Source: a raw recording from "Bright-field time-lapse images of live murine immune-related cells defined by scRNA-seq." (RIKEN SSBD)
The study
The depositors filmed single live mouse cells, then isolated them with an automated cell picker and assigned each cell's type by single-cell RNA sequencing. One set covers three cell lines (T cell, leukemia, hematopoietic progenitor); the other covers primary peripheral blood mononuclear cells (CD4+ T, CD8+ T and B cells).

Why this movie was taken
It is one of many recordings that pair a cell's appearance over time with its sequenced type; it was not chosen for a particular event. The cell was typed as a primary CD4+ T cell. Imaging is greyscale bright field, one focal plane, 20x objective (Nikon Ti2-E). There is no reporter: brightness is optical contrast and depends on focus. 30 frames, 1 min apart, 0 to 29 min. The field is a 32 x 32 µm crop, enlarged 4x (0.08 µm per pixel as shown), with fixed contrast and no frames dropped or averaged. The crop appears to be re-centred in each frame (inferred), so travel across the dish cannot be read. Any other cell in view is of unknown type, and no label marks the picked cell. No treatment, stimulus or control is recorded; medium, temperature and substrate are unknown.

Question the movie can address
What do the shape, outline and internal contrast of this cell, and anything else in view, do over 29 minutes, if anything?

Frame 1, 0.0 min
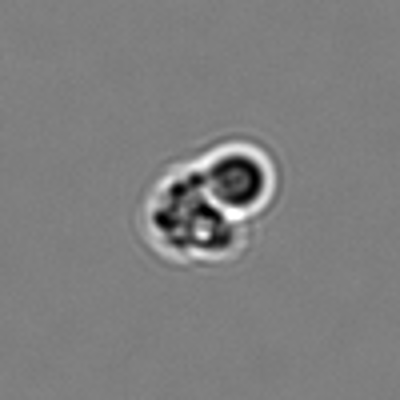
The system is a primary mouse CD4+ T cell from blood, typed by sequencing after filming. In its resting state such a cell is small, roughly 6-7 µm across, with a nucleus that nearly fills it and a thin rim of cytoplasm. A cortical actin-myosin network under the membrane sets its shape. From other work, resting T cells are round in suspension, and polarise into a leading edge and a trailing uropod when they crawl. With no recorded stimulus, the movie probes only spontaneous behaviour: whether the cortex keeps remodelling and whether any contact persists.

At the start there are two joined parts. One is a smooth, nearly spherical body about 5-6 µm across including its bright rim, as expected of a rounded, tense cell surface. The other is broader, about 7-8 µm, with a lobed edge and coarse internal contrast, suggesting a flatter or ruffled body with folds, granules or vacuoles.

They could be a small round cell, such as a lymphocyte or a red cell, touching a spread or damaged one. They could also be one cell with a large bleb or a rounded cell body and a spread protrusion. A single frame cannot separate these, or show which part was picked as the T cell. Whether the parts move independently should help.

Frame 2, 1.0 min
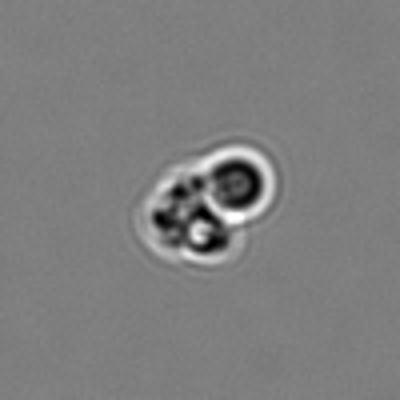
The two parts stay joined and differ in how much they change. The round body keeps its smooth, near-spherical outline, so over this minute its surface shows no bleb, ruffle or leading edge, which fits a resting lymphocyte under even cortical tension but equally a passive sphere.

The lobed body keeps its overall footprint, and its dark patches stay in roughly the same places. Within the lobe farthest from its outer edge and nearest the sphere's underside, the bright spot has broadened into a crescent, and the dark material around it now forms a more continuous rim. This could be a vacuole or fold shifting as the cytoplasm and cortex rearrange, though a slight tilt or focus change would do the same, so one interval does not establish active remodelling. The persistent junction shows only that the parts did not drift apart in a minute; it still does not separate one cell from two.

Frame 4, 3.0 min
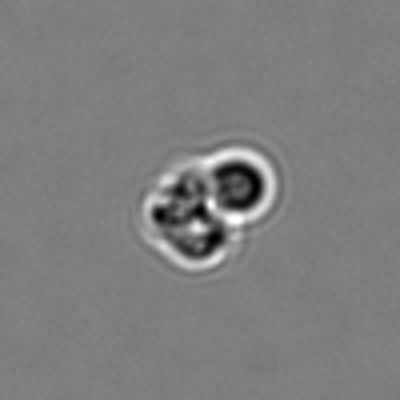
The lobed body changes shape abruptly and then partly settles, which could be a living cortex pushing some stretches of membrane out and pulling others in, or a small roll that brings another face into view. The lobe beneath the sphere bulges outward by roughly 0.4 to 0.7 µm, and the thin, pale margin beside it draws in, nearly all between 1 and 2 min. By 3 min the notch between the two lobes has given way to a nearly straight edge, and a new indentation lies on the side facing away from this lobe. In the same first minute the dark spots next to the upper junction fade and the bright crescent becomes a compact spot, so interior and edge change together.

The sphere hardly changes, which argues against a focus shift of the whole field. It does not exclude a roll, because a smooth sphere looks the same from every side, and the lobed interior does turn by about 6° as the bulge appears. Both an active and a passive lobed body therefore remain possible, as do two touching cells or one taut body with a protrusion.

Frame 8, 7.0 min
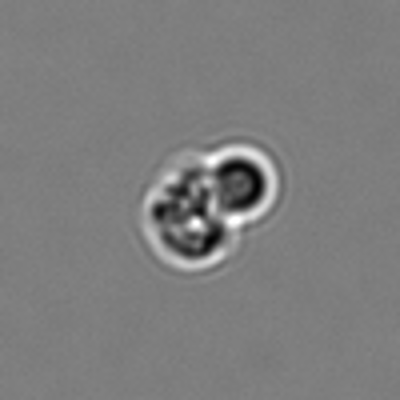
The lobed body is rounding up on its free side while pushing out a thin margin beside the sphere. The indentation seen at 3 min fills by about 5 min. The straight edge then bows into a smooth arc by 6 min and changes little after that. The earlier edge changes were therefore reversible, as expected if a living cortex locally loosens its contraction and internal pressure fills the dents, though passive swelling could also round the edge.

Next to the upper junction, a pale margin without the coarse internal contrast widens gradually from 4 min and persists at 7. In other cells, blebs usually inflate and retract within a minute or two, so this slower growth slightly favours an actin-driven lamella, but a long-lived bleb remains possible.

The main dark patches and the bright spot largely keep their places, so the periphery remodels more than the interior. The sphere stays smooth and attached, still consistent with either two cells or one.

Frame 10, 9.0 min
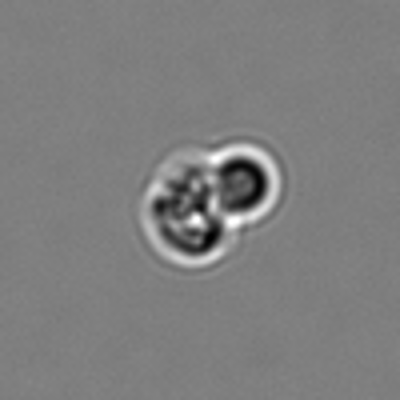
The lobed body keeps enlarging the clear margin beside the upper junction, now mainly by spreading sideways along its edge, away from the sphere. The bright, indented stretch of rim bordering the margin at 7 min fades by 8 min. By 9 min, a broader pale cap with a smooth, curved outline has replaced it. The dark patches stay behind the cap, as if cytoplasm enters while the nucleus or larger organelles are held back.

The margin has now grown for about five minutes without retracting, which still argues against a typical short-lived bleb. Its smooth, ruffle-free outline, however, weakens my slight preference for an actin-driven lamella: a slowly filling bleb, where the membrane has lifted from a weakened cortex, fits about equally well. In other work, injured cells can also form persistent clear blebs, so growth alone does not prove good health.

The opposite lobe and the bright spot change little. The attached sphere keeps its round outline but has slowly enlarged, from about 5.9 µm across at the start to 6.2 µm now, and its centre has become a little paler. Water uptake could do this, as could a slight focus change.

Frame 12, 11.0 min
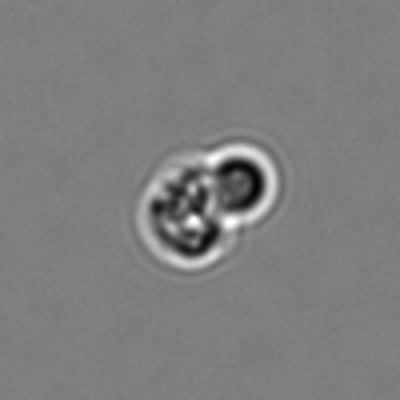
The lobed body is drawing its clear cap partly back in, so the protrusion that grew for about five minutes is reversible. The cap flattens from 9 to 10 min and is narrower by 11, its edge receding by about 0.2 to 0.3 µm while the sphere's outline stays the same. The notch where the cap met the free side also smooths out, leaving one nearly continuous curve.

If this is a bleb, actin has probably reassembled under the lifted membrane and myosin is pulling it back. A lamella losing actin faster than it adds it would look much the same. Retraction makes a permanently detached, injury-type bleb less likely, though local tilting could also make a clear cap look narrower.

The main dark patches and the bright spot nearly keep their arrangement, so the visible interior is not being emptied into the cap or reorganised by its withdrawal. The sphere remains attached and smooth, which still does not settle one cell or two.

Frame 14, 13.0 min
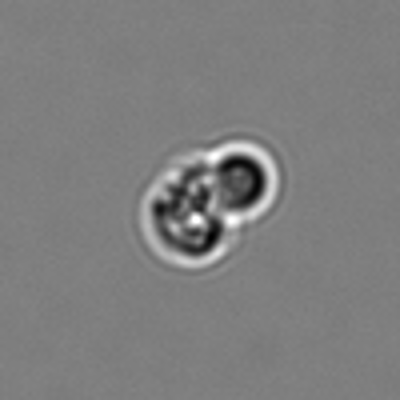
The lobed body continues to draw in its clear cap, slowly and mostly from the cap's outer shoulder. The nearly continuous curve of 11 min starts to flatten by 12. By 13 min a shallow indentation with a bright rim separates the remaining cap from the free side, with the edge there a few tenths of a micrometre further in. The last strip of cap stays beside the upper junction, where the margin first appeared.

Withdrawal has now lasted about four minutes, roughly as long as the growth. A typical bleb in other cells retracts faster, so gradual loss of actin from a lamella, or weak myosin contraction under a reforming cortex, both seem plausible. Slow fluid loss or tilting could also contribute.

The dark patches and bright spot keep their arrangement, and the opposite lobe and attached sphere hardly change. Remodelling therefore remains confined to one stretch of edge, with no sign of polarisation for crawling.

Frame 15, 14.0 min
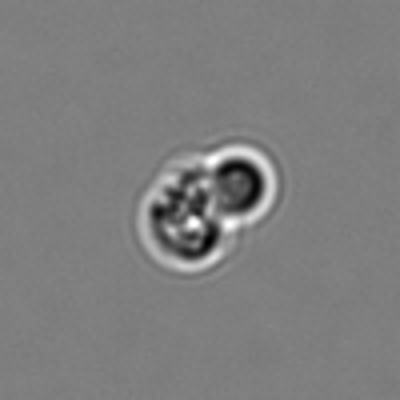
The lobed body has stopped visibly drawing in its clear cap. The pale strip beside the upper junction is as wide as at 13 min, perhaps slightly fuller at its outer shoulder, and the bright rim in the shallow indentation next to it dims a little. Inward pull and outward pressure may now be roughly balanced there, either because a re-formed cortex holds the membrane or because actin assembly again matches its loss. The difference is too small to call renewed growth, and one minute cannot separate a pause from the end of withdrawal.

The dark patches, bright spot and opposite lobe keep their arrangement, and the sphere remains smooth and attached at the same angle. The junction has thus outlasted a full cycle of edge growth and partial withdrawal, so it is probably adhesive or continuous rather than a chance touch. This still fits either two adherent cells or one cell.

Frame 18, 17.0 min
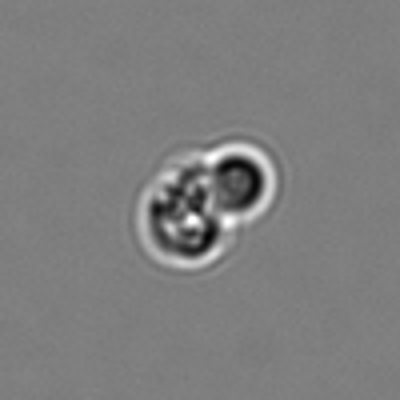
The lobed body has paused its cap withdrawal, while its end farthest from the sphere moves slowly outward. The strip of cap beside the upper junction keeps nearly the same width from 14 to 17 min, so the stop seen at 14 was a real pause of at least three minutes, with inward and outward forces there roughly balanced.

Meanwhile the far end advances by about 0.1 to 0.15 µm relative to the dark patches. The adjoining stretch toward the lobe beneath the sphere does not follow, so the arc between them looks flatter, and faintly dented at 17 min, without having been pulled in appreciably. Internal pressure filling a softer cortex could push the far end out, as could slow spreading or water uptake. Over three minutes the shift is only just above the scatter, so it needs to continue before it counts as a protrusion.

The dark patches, bright spot and smooth attached sphere hold their arrangement, so neither crawling polarity nor separation appears.

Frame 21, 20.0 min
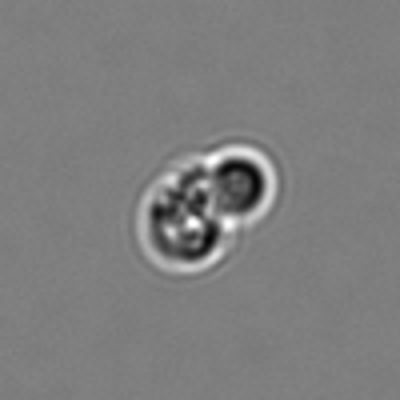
The lobed body keeps moving its far end outward, by a further 0.1 to 0.2 µm from 17 to 20 min and about 0.3 µm since 13 min. The stretch that lagged at 17 min now follows, so the faint dent is gone and the far end is one smooth, fuller arc. An advance sustained for several minutes is unlikely to be flicker. Slow spreading of a thin margin could produce it, as could swelling that stretches the softest part of the cortex, or a slow roll.

The remaining cap beside the upper junction keeps nearly its 17 min width, extending its pause to about six minutes, and the free side next to it does not move. The advance is therefore local, which argues against a focus change. A membrane held by a re-formed cortex would explain the resting cap, as would balanced actin assembly and loss.

The coarse dark patches and bright spot hold their places, and the sphere stays smooth and attached. The body is lengthening away from the sphere, but too slowly for the polarisation T cells show within a few minutes of meeting a chemokine [PMC12457651]. This does not separate one cell from two.

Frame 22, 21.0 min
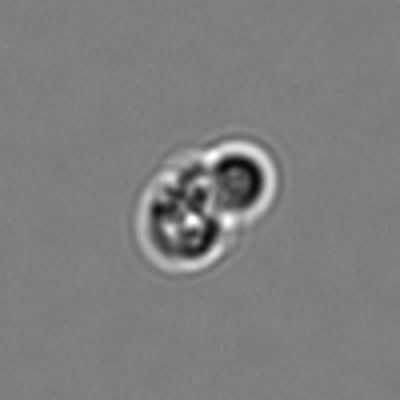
The lobed body shows no clear new change over this single minute. Its far end sits slightly less than 0.1 µm farther out, within the scatter but in line with its slow advance of about 0.04 to 0.05 µm per minute since 13 min, so the advance has probably not stopped.

Relative to the neighbouring edge and interior, the cap's outer shoulder keeps its place to within a few hundredths of a micrometre, while the bright rim bordering it inward persists. The pause in withdrawal has now lasted about seven minutes, with no regrowth that can be told from flicker. The arc toward the far lobe stays smooth.

The dark patches and bright spot keep their arrangement, and the sphere stays smooth and attached. The two parts shift almost together, consistent with a firm junction but not deciding between one cell and two.

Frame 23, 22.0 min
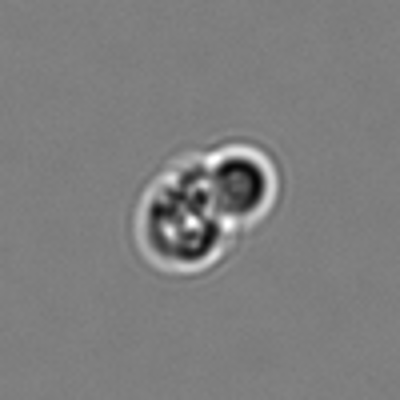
The lobed body keeps its shape over this minute, and its clear cap has not regrown. Measured against the neighbouring dark patches, the strip beside the upper junction keeps its 21 min width. The pause in withdrawal now spans about eight minutes, consistent with a cortex that resists internal pressure, or with actin assembly matching its loss.

The end opposite the sphere lies slightly farther out again. One minute's step is within the scatter, but it continues a drift that since 13 min has carried this end outward by nearly half a micrometre, so slow spreading or swelling is still under way. The interior keeps its coarse pattern; one elongated bright patch near the free side looks sharper, which slight tilting or movement of a fold or organelle could explain.

The smooth sphere and the lobed body turn slightly as one unit, keeping their spacing and relative angle to within about 0.05 µm. The junction therefore behaves as stiff, as expected of firmly adherent cells or of two parts of one cell.

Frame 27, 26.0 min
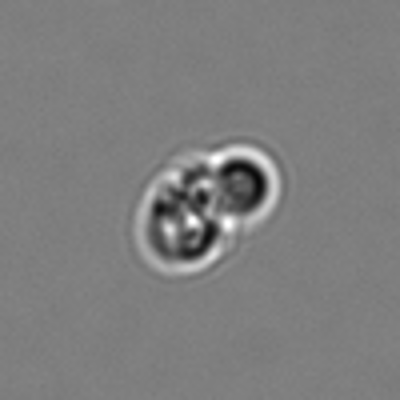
The lobed body goes on lengthening away from the sphere. Its far end advances by another 0.2 µm from 22 to 26 min, about 0.6 to 0.7 µm since 13 min, at a nearly steady 0.05 µm per minute. The main interior pattern stays in place behind it, while the elongated bright patch inside gradually lengthens toward the advancing end. Cytoplasm spreading into a thin margin could explain this, as could water uptake that stretches the most compliant cortex, or a slow roll.

The free side next to the cap does not share the movement. It straightens slightly from about 24 min and its bright rim thins. The clear cap beside the upper junction keeps nearly the same width from 22 to 26 min, so its pause spans about twelve minutes. That favours a margin stably held by cortex or by membrane-to-cortex attachment, although balanced actin assembly and loss remains possible. A thin pale margin in the lower notch becomes a little clearer, but too faintly to call a new protrusion.

The smooth sphere remains attached at an unchanged distance. The pair holds together mechanically, but one cell or two is still undecided.

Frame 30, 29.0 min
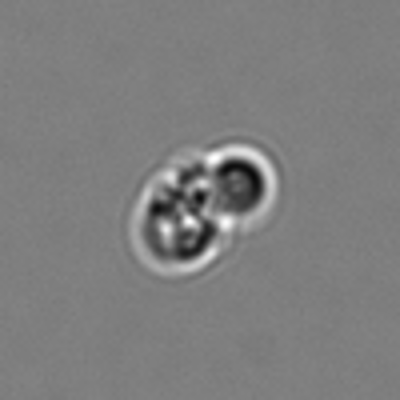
The lobed body continues its slow outward advance at the end farthest from the sphere, by another 0.15 µm or so since 26 min, mostly by 28. In all, this end has moved about 0.8 µm away from the dark patches since 13 min, while the stretch beside the cap has stayed in place or straightened. The rim at the advancing end has become broader and paler, as expected of a thinner or more watery margin. Slow spreading, swelling of a locally softer cortex, or rolling could all contribute.

The cap's outer shoulder keeps its width, but its part next to the upper junction becomes slightly fuller, by about 0.1 to 0.2 µm, too faintly to call regrowth. The main dark patches and bright spots remain recognisable.

The attached sphere stays smooth and round, yet it is now about 6.5 µm across against 5.9 µm at the start, and its dark ring and pale centre contrast less. Slow water uptake would enlarge and dilute it in this way, although some focus drift may contribute.

Over 29 minutes, the lobed body showed one slow, partly reversible protrusion and one slow lengthening, without visible crawling polarity. Neither one cell or two, nor which part was sequenced as the CD4+ T cell, is settled.

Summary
A T cell's shape reflects a balance between inward actin-myosin tension and outward forces from internal pressure and actin assembly. Here a smooth sphere, about 6 µm across with its rim, stays joined to a broader lobed body whose edge visibly remodels. Between 1 and 2 min the lobed body changes abruptly, by reshaping or by a small roll, and by 7 min its notches and dents fill and its free side rounds up. From about 4 to 9 min it extends a clear cap beside the upper junction, which withdraws by roughly half a micrometre by 13 min and then stays nearly constant. The cap could be a slow bleb over weakened cortex or a small actin-driven lamella.

From about 13 min to the end, the far end of the lobed body advances about 0.8 µm at a nearly steady 0.05 µm per minute, measured against its own interior. The sphere also enlarges by about a tenth in diameter over the movie while losing contrast. Slow spreading explains only the first; slow water uptake could explain both. No leading edge and uropod form.

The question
The movie answers the question partly. It shows clearly that the two parts remain attached at a nearly fixed spacing, that the sphere stays round, and that the lobed body changes shape. Frames at 0 and 7 min show rounding; 7, 9, 11 and 13 min show cap growth and partial withdrawal; 13, 20 and 29 min show the steady advance of the far end. The main dark and bright patches remain recognisable from 7 min, although a bright patch near the free side enlarges. The movie does not establish one cell or two, which part was sequenced, cell health, or migration across the dish. In companion recordings, single T and B cells have a mottled interior, as the lobed body does and the smooth sphere does not. This makes the lobed body the better, but unproven, candidate for the T cell.

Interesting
1. The partly reversible cap could reflect local cortical weakening and repair, or balanced actin turnover. Its four-minute withdrawal is slower than the one to two minutes usual for blebs [PMC4632591]. I am confident in the shape change, but not the mechanism. Imaging membrane and F-actin together would distinguish an initially actin-poor bleb from an actin-filled lamella; myosin inhibition would test withdrawal.

2. The lobed body lengthens while the sphere enlarges and pales. In other work, cells that lose membrane integrity take up water, swell and form blisters within an hour [PMC3720895], so failing volume control is one reading; spreading plus a small focus drift is another. The free side beside the cap does not move outward, so focus alone is unlikely. I am confident in the far-end advance, moderately confident in the enlargement, and unsure of the cause. A viability dye with volume measurement and a substrate-contact assay would separate these.

3. The interior of the lobed body is unusually still: from 7 min its pattern is almost identical from minute to minute, whereas single T and B cells in companion recordings show a largely new pattern each minute, as if turning or churning. The pair may be anchored and unable to turn, or internally inactive. I am confident in the contrast, not in its meaning. Labelling mitochondria or tracking granules at short intervals would show whether the interior still moves.

4. The junction changes between 0 and 7 min: its bright dividing line becomes diffuse, and the sphere's dark ring opens toward the lobed body. The parts may overlap more or widen their contact, but tilt could look the same, and their spacing hardly changes from 5 min on. I have low confidence in contact widening. Membrane, DNA and lineage labels in a z-stack would test contact area and cell number; gentle flow would test adhesion.

